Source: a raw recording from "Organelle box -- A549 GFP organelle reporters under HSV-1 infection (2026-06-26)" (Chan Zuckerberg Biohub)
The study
Live A549 human lung adenocarcinoma cells, each well carrying one GFP-tagged organelle marker, are left uninfected or given mCherry-tagged herpes simplex virus 1 (HSV-1) at MOI 3, and imaged every 3 h on a spinning-disk confocal.

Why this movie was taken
It is one of 32 infected fields (wells B3, C3) with the SLC3A2 marker; 9 uninfected fields (well A3) are the control. The collection follows several organelle markers with and without infection; nobody chose this field for what it shows. Four panels of one field: top left, GFP-SLC3A2 (plasma membrane), a maximum projection that may not span the cells' whole depth; top right, label-free phase, one plane; bottom left, the virus's mCherry, which reports infected cells, one plane; bottom right, Hoechst (DNA), one plane. 5 frames, at 0, 3, 6, 9 and 12 h after virus was added; later frames, with no cells in focus, were cut. 0.352 µm per pixel. Fluorescence has fixed contrast, gamma 0.7, and the brightest parts can saturate; bleaching, drift and focus are uncorrected. Cells can move, divide or detach unseen between frames, and fields of a well may overlap.

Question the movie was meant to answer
Do the plasma-membrane marker, cell shape, nuclei and viral mCherry signal change over 12 h after HSV-1 is added, and if so when and in which cells?

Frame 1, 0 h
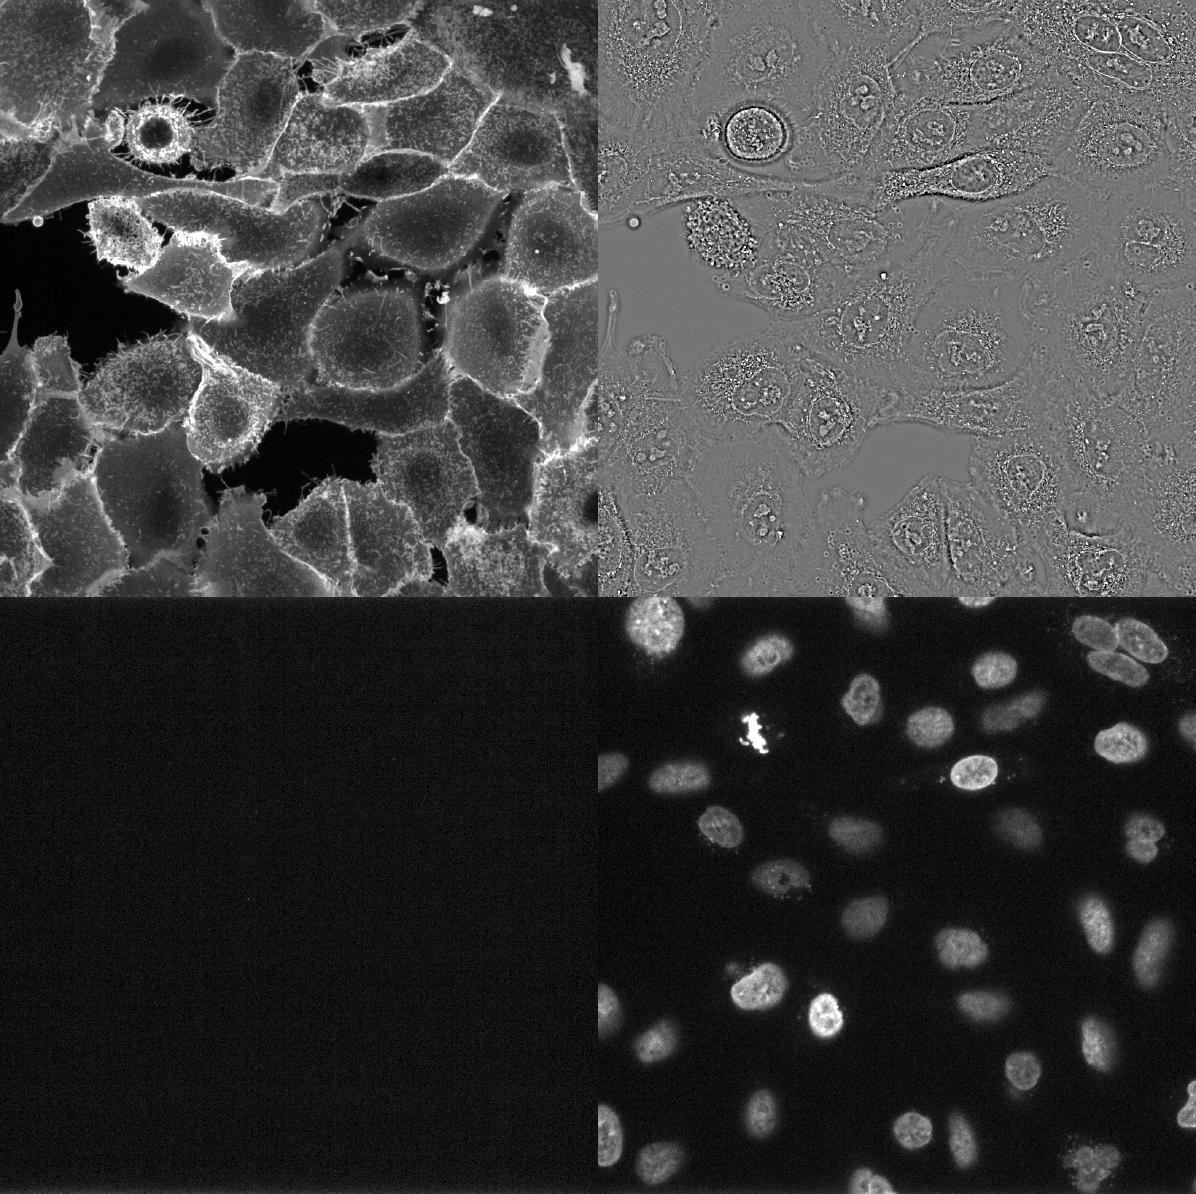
These A549 cells are lung epithelial cells growing as an adherent sheet, and the GFP tag is on SLC3A2 (CD98hc), the chaperone subunit that carries amino-acid transporters such as LAT1 to the cell surface and also binds integrins. The marker therefore outlines the plasma membrane: it is strongest where neighbours abut and membranes stack or fold, and it picks out short surface protrusions, probably microvilli, and fine fibres at free edges. HSV-1 is known to fuse with the cell, send its capsid to the nucleus, and there transcribe and replicate its DNA, while cells often lose adhesion and round up. The experiment asks when viral mCherry appears and whether membrane, shape and nuclei change with it.

At 0 h the virus has not yet been expressed: mCherry is at background in every cell. Most cells are flat and spread, leaving a few open gaps, with oval nuclei and distinct nucleoli in phase. One rounded cell is in mitosis, its chromosomes condensed into a bright plate and its surface bristling with fibres. Below it, a small, granular, contracted cell keeps an interphase nucleus and may be stressed. Three clustered nuclei without clear membrane between them suggest a multinucleated cell. Rounding and multinucleation thus predate any viral effect.

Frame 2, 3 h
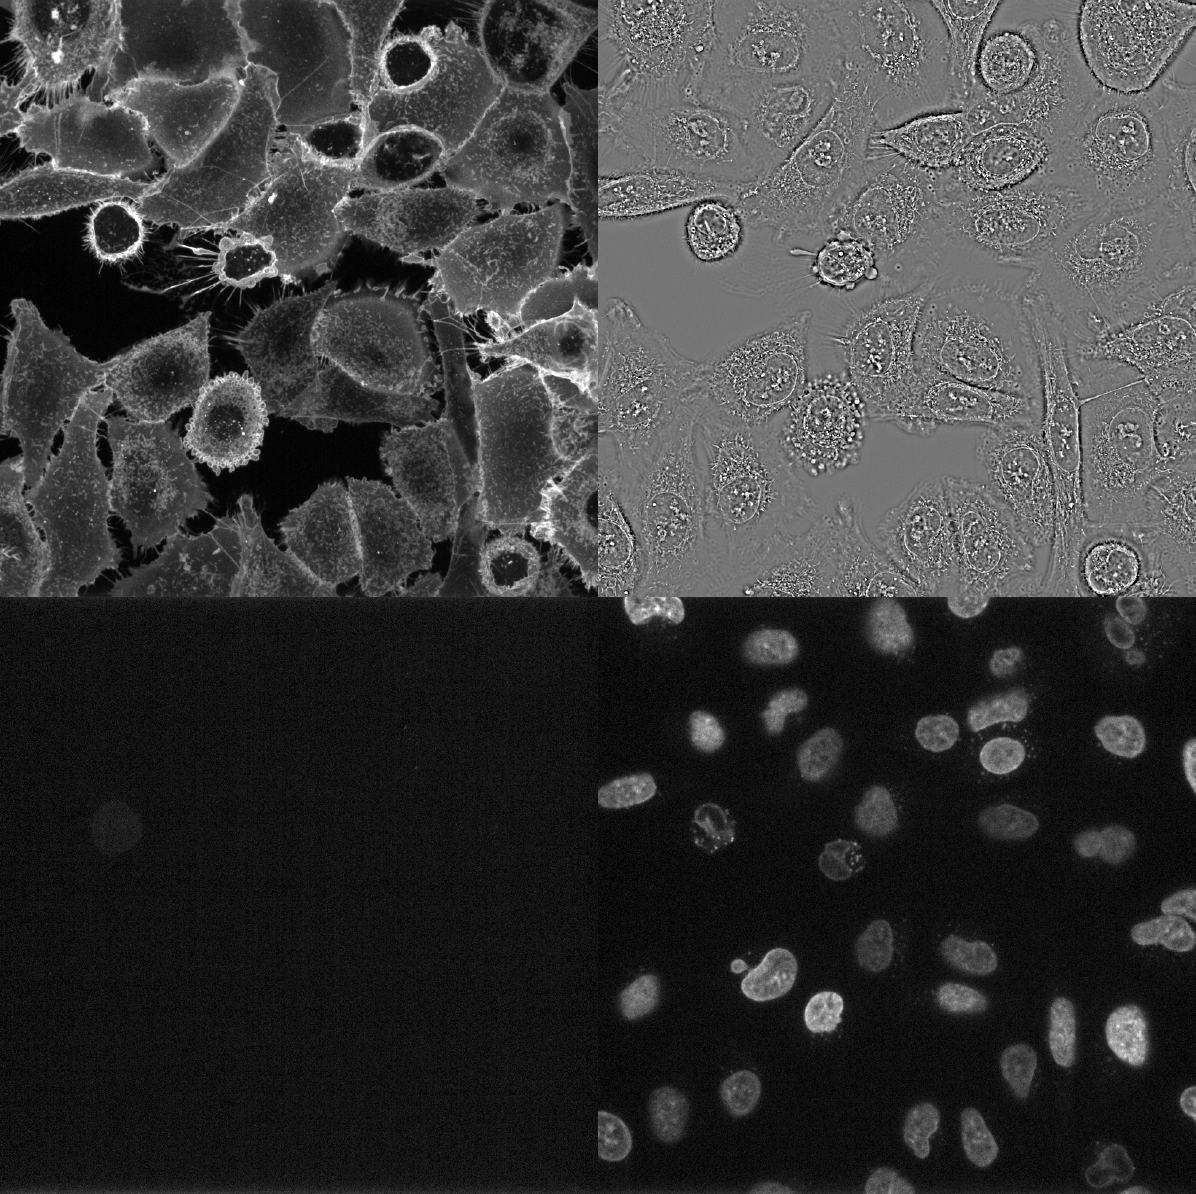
Adhesion is failing in a subset of cells, and one cell now shows the first possible viral expression. That cell has faint, diffuse mCherry. It is rounded and spiky and lies where the small granular cell was, so it is probably that already contracted cell; with a signal this weak, autofluorescence in a dying cell remains possible. Its DNA is dim and patchy, mostly at the nuclear rim, with scattered puncta. HSV-1 replication compartments push chromatin outward, in Vero cells from about 4 h [PMC6832731], but cell death could look similar.

A neighbour has contracted into a blebbing ball, trailing SLC3A2-positive retraction fibres over the area it probably occupied. Its DNA is also dim and rim-confined, so nuclear change, like rounding, may precede reporter detection. A third cell is covered in small blebs around an intact nucleus, and the multinucleated cell has drawn up from a flat sheet into a thick dome. None of these three has detectable mCherry, so unrelated stress also remains possible. Rounded cells look hollow because the projection probably misses their tops.

Adhesion still works elsewhere: two flat cells lie side by side where the mitotic cell was, so it probably divided and its daughters spread. Gaps have widened, with cells covering about 80% of the field instead of 90%, yet most cells remain spread with SLC3A2 still outlining their surfaces.

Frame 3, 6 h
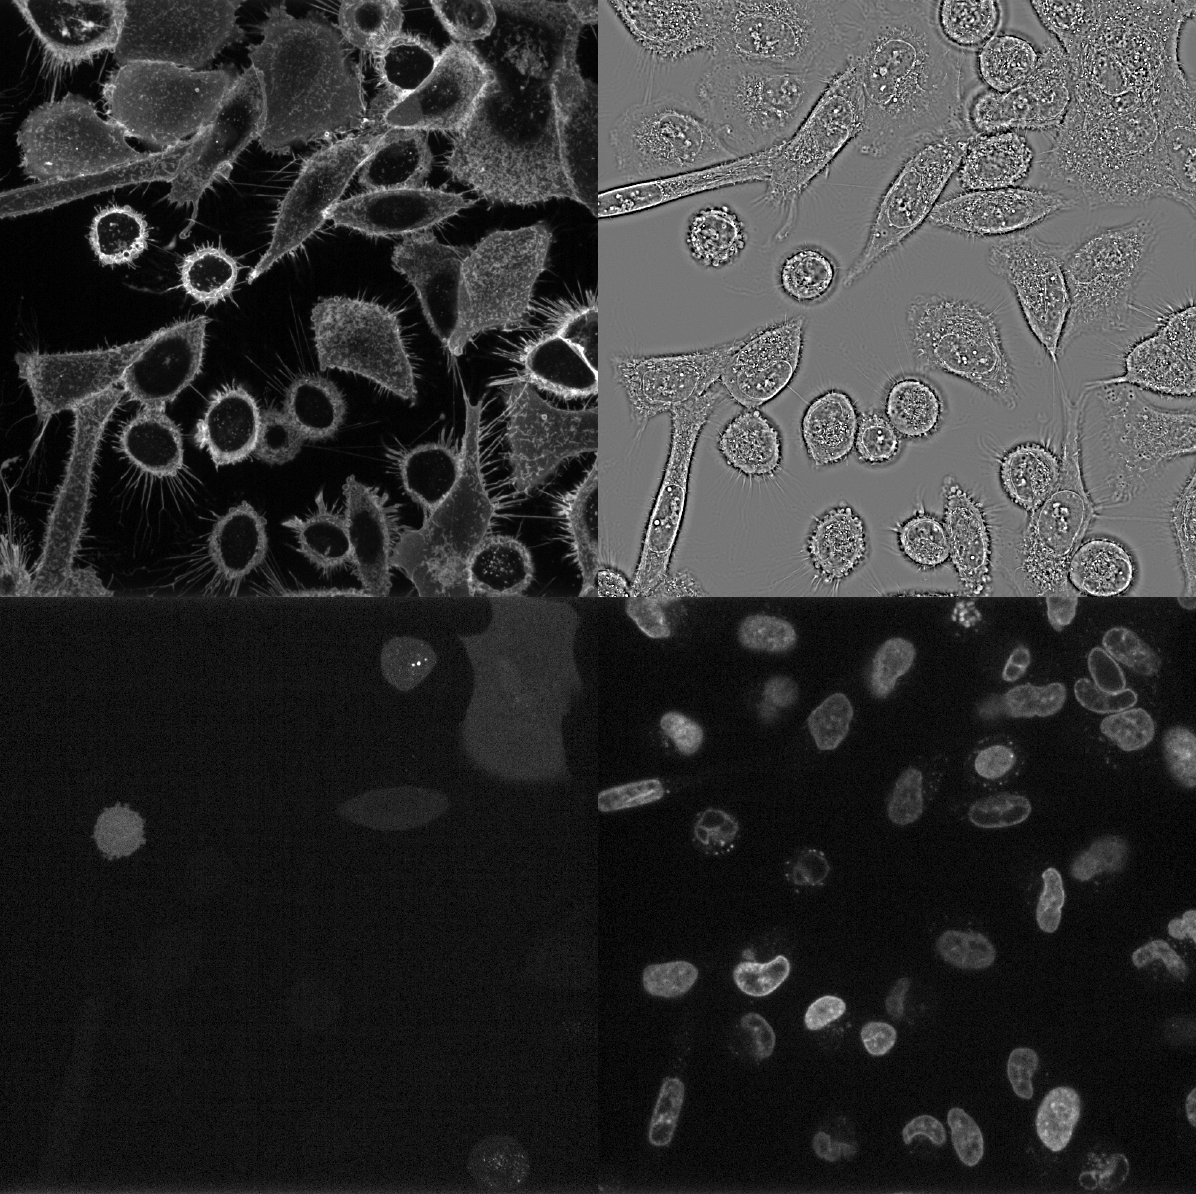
Contraction has now spread from a few cells to much of the sheet, with cells covering about half the field instead of four-fifths, and viral expression is established in a minority. The cell with faint mCherry at 3 h is about eight times brighter, which favours viral expression over autofluorescence. Clear new signal appears in a spindle-shaped cell, in two rounded cells with bright puncta, and in a large, flat cell containing several nuclei. About five more cells, spread as well as rounded, are barely above background, including the neighbour that blebbed at 3 h.

The multinucleated cell was a thick dome at 3 h and has flattened again, so contraction can reverse. It has probably fused with its neighbour: the SLC3A2 boundary between them is gone, and mCherry is even across the cell, including around a nucleus that was separate at 3 h.

Many cells have rounded or narrowed, leaving SLC3A2-positive retraction fibres anchored where they had spread. SLC3A2 remains on their surfaces, so the membrane is being reshaped, probably by cortical contraction and adhesion loss, rather than losing the marker. Most rounded cells have little or no detectable mCherry, while the spread multinucleated cell has it: reporter level does not predict rounding. More nuclei now show rim-enriched or crescent-shaped DNA, consistent with replication compartments displacing chromatin, though unproven. Both cells that blebbed at 3 h have largely lost their blebs and rounded.

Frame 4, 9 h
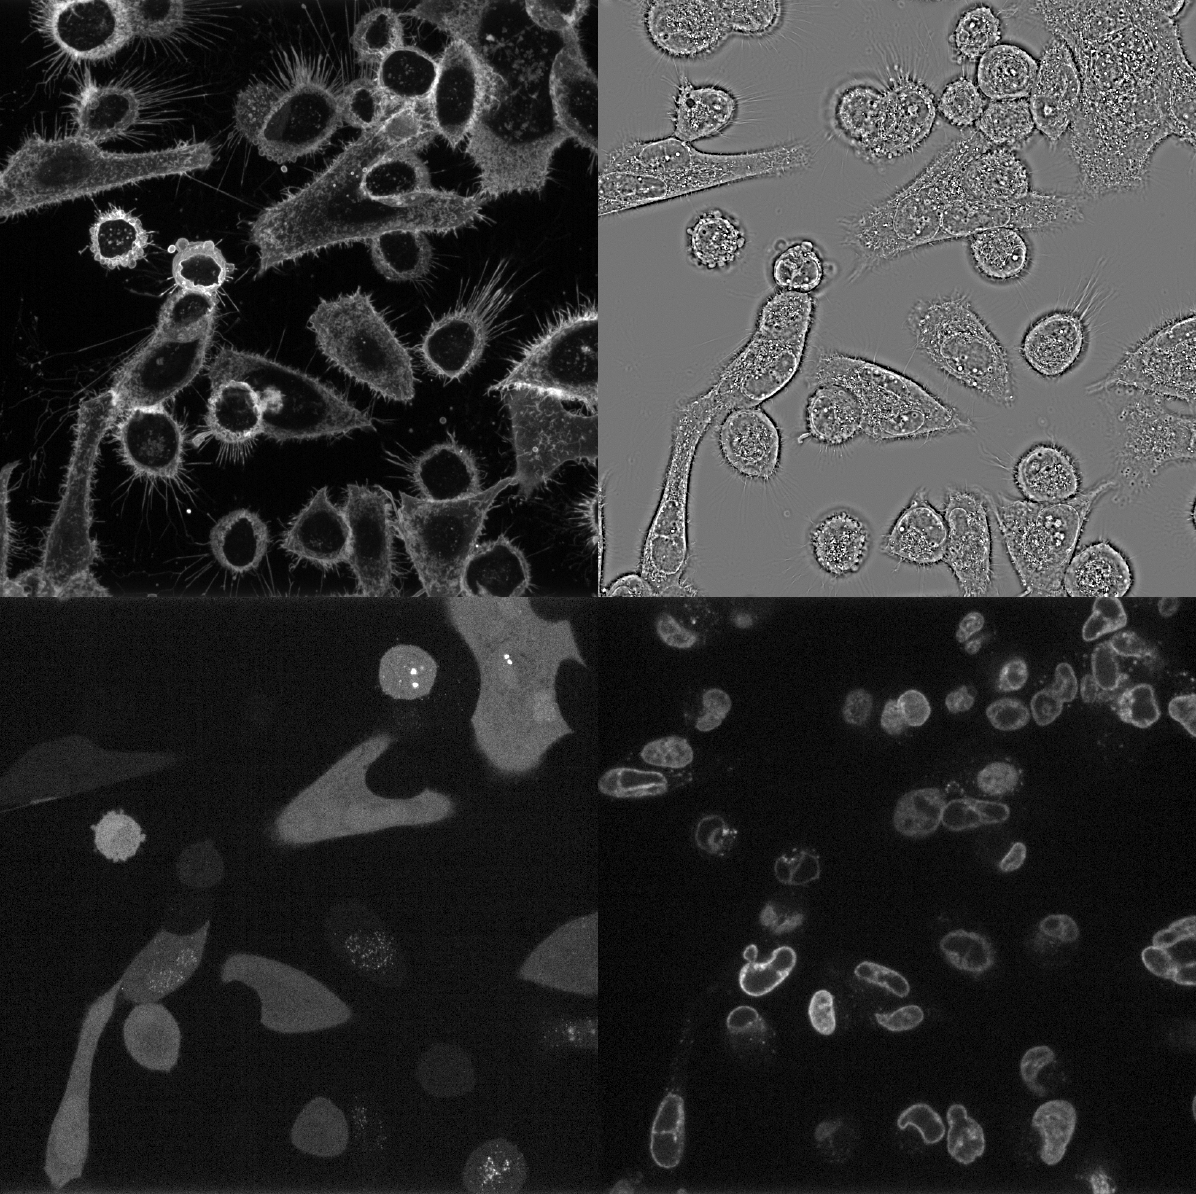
Viral expression has now spread to many more cells, and some infected cells are probably fusing. At 6 h two spindle-shaped neighbours were separated by membrane and only one carried mCherry. Now one V-shaped cell holds two adjoining nuclei and continuous mCherry, with no SLC3A2 boundary between them. The rounded cell in its notch stays dark, arguing against simple overlap. Two small rounded cells lower in the field seem to have respread as one binucleate, mCherry-positive cell, so rounding may be reversible. HSV-1 glycoproteins (gD, gH/gL, gB) can drive such fusion when displayed on the cell surface, though unseen migration cannot be excluded over 3 h.

Several spread cells near the upper edge have meanwhile rounded on retraction fibres, mostly without detectable mCherry. DNA is increasingly confined to nuclear rims in mCherry-positive cells, consistent with expanding replication compartments. Some cells show mCherry puncta clustered by the nucleus, perhaps viral assemblies or lysosomes. SLC3A2 persists at the surface, including on blebs that have returned on two cells.

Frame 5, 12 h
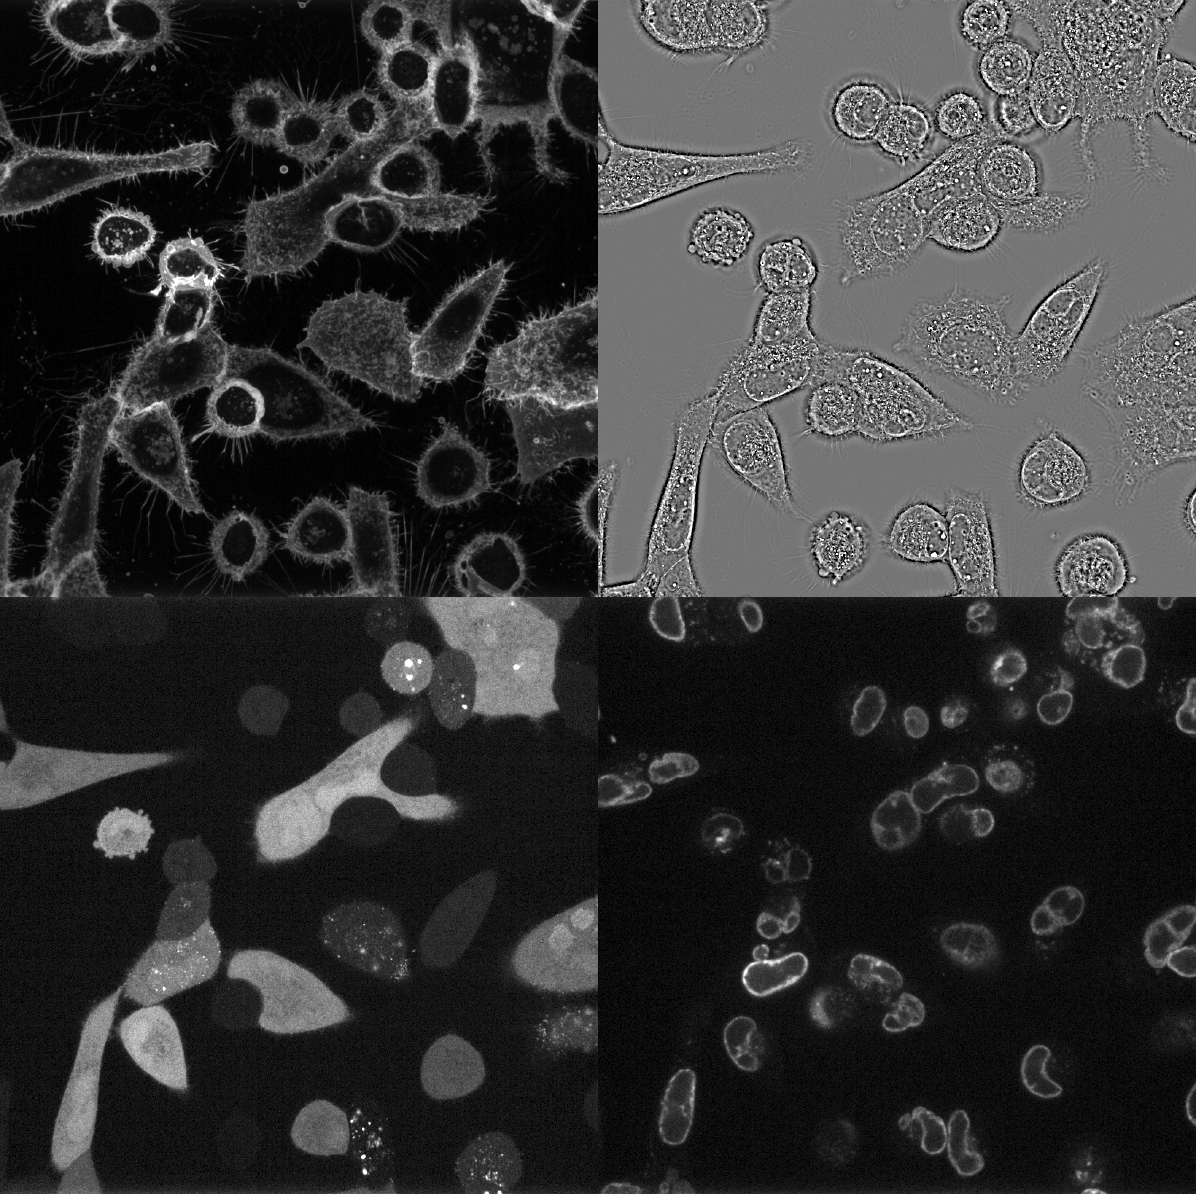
Viral expression is now detectable in nearly every cell, up from about two-thirds at 9 h; one rounded cell stays clearly dark. Several rounded cells that were dark at 9 h show faint mCherry, supporting rounding before reporter detection, while most already positive cells brighten. The V-shaped cell keeps continuous mCherry around both nuclei, strengthening the case for fusion. The rounded cell in its notch and a second one now pressing into it are themselves weakly positive, at a tenth of its level or less, yet stay distinct, so contact between expressing cells is insufficient. mCherry also exceeds cytoplasmic levels in some nuclei, suggesting nuclear accumulation of the reporter, although a teardrop-shaped cell shows the reverse.

Rounding is partly reversible: two rounded cells have respread into spindle and teardrop shapes, both mCherry-positive. Conversely, the large multinucleated cell has retracted one margin, leaving thick SLC3A2-positive strands. One spread, vacuolated cell that was mCherry-negative at 9 h has disappeared, perhaps by detachment. In the central flat cell, fine perinuclear puncta have become larger and spread outward, possibly through vesicle trafficking or coalescence, and diffuse mCherry has risen about threefold, so it is expressing, only more slowly. More nuclei have hollow DNA rims, consistent with expanding replication compartments, while SLC3A2 still marks the surface.

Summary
A549 cells began as a spread sheet with SLC3A2 outlining their surfaces and contacts, and with no detectable mCherry at 0 h. In HSV-1 infection generally, capsids deliver DNA to the nucleus, where viral transcription and replication reorganise chromatin. Here a few cells had rounded or blebbed by 3 h, one contracted cell showed faint mCherry, and a mitotic cell had probably divided into two spread daughters. By 6 h much of the sheet had contracted, leaving SLC3A2-positive retraction fibres where cells had been attached, although only about ten cells expressed detectable mCherry, half of them barely. A multinucleated cell had by then domed, respread and probably fused with a neighbour. By 9 h about two-thirds of cells were positive, and two spindle-shaped neighbours had probably become one V-shaped cell with two nuclei. By 12 h nearly every cell was positive, including most that had rounded early, and two more rounded cells had respread. DNA increasingly occupied nuclear rims, in a few cells from 3 h and in most by 9 to 12 h, consistent with viral replication compartments displacing chromatin. Many cells thus rounded first and became reporter-positive later, though some expressed while spread. SLC3A2 remained at their surfaces.

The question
Yes: cell shape, nuclei and mCherry change, and SLC3A2 is redistributed with shape. Shape changes begin in a few cells at 3 h and are widespread by 6 h: the area covered falls from about 90% of the field at 0 h to 80, 50, 40 and 35% at 3, 6, 9 and 12 h. mCherry is faint in one cell at 3 h, present in a minority at 6 h, in most cells at 9 h and nearly all at 12 h. Rim-enriched nuclei rise from about 1 in 35 at 0 h to a third at 3 h, over half at 6 h and over two-thirds from 9 h; part of the 3 h rise may reflect sharper focus. SLC3A2 moves from continuous contacts to rounded surfaces and retraction fibres without obvious loss; its small decline is no larger than in one uninfected field, and projection and rounding alter brightness. Rounding does not track mCherry level cell by cell. In three uninfected fields over the same 12 h, cells spread to cover more area (about 50 to 80%), kept dividing, showed no mCherry and rarely had rim-enriched nuclei, while infected fields from the same and another well repeated the sequence. The widespread contraction, nuclear change and mCherry therefore go with adding virus, although a few abnormal cells existed at 0 h and the 3 h gaps limit tracking.

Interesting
1. Rounding precedes detectable mCherry in many cells and can reverse: one cell rounded and dark at 9 h is spread and positive at 12 h, and the multinucleated cell domed at 3 h and was flat and positive at 6 h. Early viral products might weaken adhesion temporarily; handling stress alone is unlikely, since uninfected fields kept spreading. HSV-1 pUL7-pUL51 is known to stabilise focal adhesions and delay rounding [PMC5215335], so later viral products might restore attachment. The order is fairly certain, the cause is not. Imaging every 10 min with mock and UV-inactivated virus, plus an immediate-early reporter, would test this.

2. Fusion appears selective. The V-shaped cell shares mCherry across two nuclei, while rounded cells pressed against it stay distinct and at most a tenth as bright, although by 12 h they too express mCherry. Low receptor exposure or high cortical tension might resist fusion. Fusion is probable; the explanation is a guess. Mixing cells with two cytoplasmic dyes, with or without gB-null virus, would test it.

3. Some cells carry mainly mCherry puncta with little diffuse signal. The central flat cell starts this way at 9 h, but its diffuse signal triples by 12 h while its nucleus is not fully hollow, suggesting slow expression. A narrow spread cell keeps very low diffuse signal and coarse puncta at 12 h, yet its nucleus is hollow, so it does not look abortively infected. Uninfected fields lack such puncta, which makes ordinary autofluorescence unlikely; virus assemblies or mCherry held in lysosomes remain possible. LysoTracker, capsid staining and ICP4/ICP8 staining would separate these.

